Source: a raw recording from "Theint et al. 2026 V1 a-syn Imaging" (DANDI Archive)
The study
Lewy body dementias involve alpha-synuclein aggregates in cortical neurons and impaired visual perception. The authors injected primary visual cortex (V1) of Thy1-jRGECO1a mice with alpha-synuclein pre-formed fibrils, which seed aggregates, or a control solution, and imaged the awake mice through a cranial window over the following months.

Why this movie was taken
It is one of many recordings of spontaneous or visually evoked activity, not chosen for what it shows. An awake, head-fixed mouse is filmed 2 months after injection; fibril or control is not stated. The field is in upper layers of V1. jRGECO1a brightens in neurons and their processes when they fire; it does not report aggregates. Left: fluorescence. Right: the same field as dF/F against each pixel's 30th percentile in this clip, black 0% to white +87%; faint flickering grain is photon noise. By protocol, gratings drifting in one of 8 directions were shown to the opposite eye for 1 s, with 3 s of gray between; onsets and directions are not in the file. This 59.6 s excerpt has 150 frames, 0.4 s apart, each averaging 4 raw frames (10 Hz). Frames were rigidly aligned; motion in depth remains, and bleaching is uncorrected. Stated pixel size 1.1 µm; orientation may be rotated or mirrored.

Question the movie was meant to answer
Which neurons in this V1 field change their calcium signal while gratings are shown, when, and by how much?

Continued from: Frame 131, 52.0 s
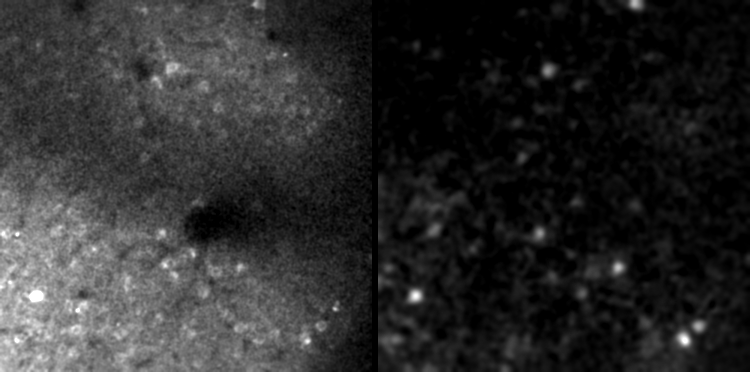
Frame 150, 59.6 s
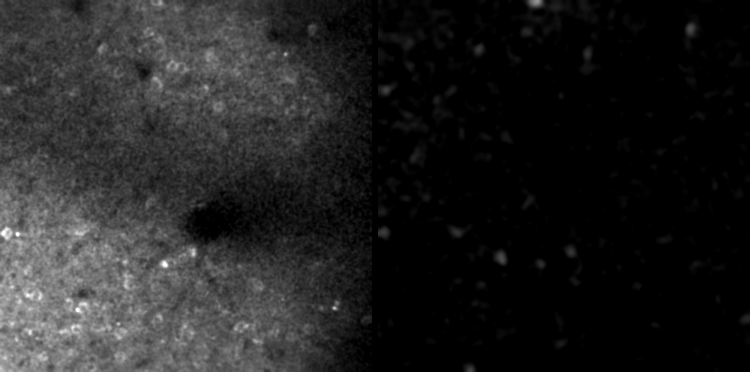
V1 settles into quiet after the 52.0 s rise, passes through two smaller rises, and ends nearly silent. By 52.4 s the bright soma in the labelled group is close to baseline. Near the lower edge an adjacent soma is bright at 53.2 s instead of the earlier pair, so this is not persistence. Neuropil is near its floor from 52.8 to 54.4 s while many rings stay visible, so the quiet is probably largely neural.

At 54.8–55.6 s two neurons burst together during a modest neuropil rise: a soma in the vessel's shadow goes beyond +87%, with a lower-edge soma equally strong. Both are falling by 56.0 s, to about half and 40%, and are residues or less by 56.4 s, as clearance after a burst would leave. The same two cells fired together at 39.2–39.6 s, exactly 16 s or four grating cycles earlier, so a shared preferred stimulus is a plausible reason.

At 58.4 s neuropil rises broadly around the dark vessel while somata respond weakly, though one lower-edge cell reaches about 60% at 58.8 s: shared input probably drove few cells strongly. Now only scattered weak somata remain. Sparse, changing activity is clear; naming the grating behind each response needs onsets and directions.

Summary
Upper-layer V1 neurons receive shared input through their dendrites, but only a few fire strongly at once. Spikes admit calcium, jRGECO1a brightens, and the signal fades as calcium is cleared, quickly in this mouse line (half-decay 110–180 ms in V1 of other Thy1-jRGECO1a mice, PMC6181368). Here a soma peak typically halves in one 0.4 s frame and drops below a fifth in two. Over 59.6 s, V1 alternated between near-silence (10.4–10.8, 18.8, 29.2, 44.0, 52.8–54.4, 56.0–56.8 s) and about 18 broad neuropil rises, mostly lasting about a second. The largest crested at 10.0, 22.4, 35.2 and, above all, 51.2 s. Each came with a different sparse set of strongly active somata, though some cells rejoined.

The clearest single-cell events ran from burst to clearance: one in the labelled group at 11.2 s, one across the vessel at 20.0–20.8 s, one in the vessel's shadow at 39.2–40.4 and 54.8–56.4 s, and two below the vessel at 40.4–42.8 and 47.2–48.8 s. At 22.0 s another neuron brightened together with its proximal processes, as expected of strong spiking. Fixed specks and the ring pattern stayed in focus with no sudden jump, so abrupt losses such as that at 10.4 s are mainly neural; small or slow movement in depth cannot be excluded.

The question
The movie answers this in good part. It shows which neurons probably fired and when. Typical active somata rose 30–80%; many of the strongest, for example at 0.8, 22.0, 31.6, 41.6 and 51.2 s, exceeded the +87% display limit, so their peaks are unknown. Amplitudes are relative to each pixel's own low level in this clip, not a pre-stimulus baseline. No camera offset was subtracted, whereas most sister recordings needed about 90 units, so percentages are probably underestimates.

Stimulus locking is visible statistically, without the onset file. The pattern of active cells resembles itself more at multiples of 4.0 s than at any other interval tested from 2.4 to 6.0 s, most clearly around 3.2–4.0, 7.2–8.0, 11.2–12.0 s and so on through the clip. About 22 of 107 active sites favour one phase of that cycle, where about 5 would by chance. The same mouse facing a black screen a month later shows no such recurrence (2 of 91 sites), while its grating recording shows it strongly. The broad neuropil rises do not hold the 4.0 s cycle and are also common with the black screen, so many are probably spontaneous or arousal-related. Which direction drove which cell, and the true evoked amplitude, still need onsets, directions and repeated trials.

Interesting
1. Gratings seem to choose which cells fire more than when the whole field rises. A soma in the vessel's shadow and one at the lower edge burst together at 39.2–39.6 and 55.2–55.6 s, four cycles apart, as two cells sharing a preferred stimulus might. The population recurrence is fairly sure; this pair is suggestive. Test by aligning to recorded onsets and directions.

2. Strong firing and neuropil activity partly separate. The number of active cells follows the neuropil (correlation about 0.7), yet somata fired strongly while neuropil was low (15.6, 19.2, 49.6 s), and the 58.4 s rise drove few cells. Local or cell-specific drive may determine who spikes. Moderately sure; test with faster imaging and with running and pupil records.

3. A few compact bright spots, in the labelled group and near the field's edges, stayed bright from 0.0 to 59.6 s with little dF/F. They could be sensor accumulated in lysosomes, as reported for jRGECO1a (PMC4846379, PMC6181368), lipofuscin, or unhealthy cells. Their constancy is clear, their identity a guess; test with z-stacks, emission spectra and LAMP1 staining, comparing fibril and control mice.

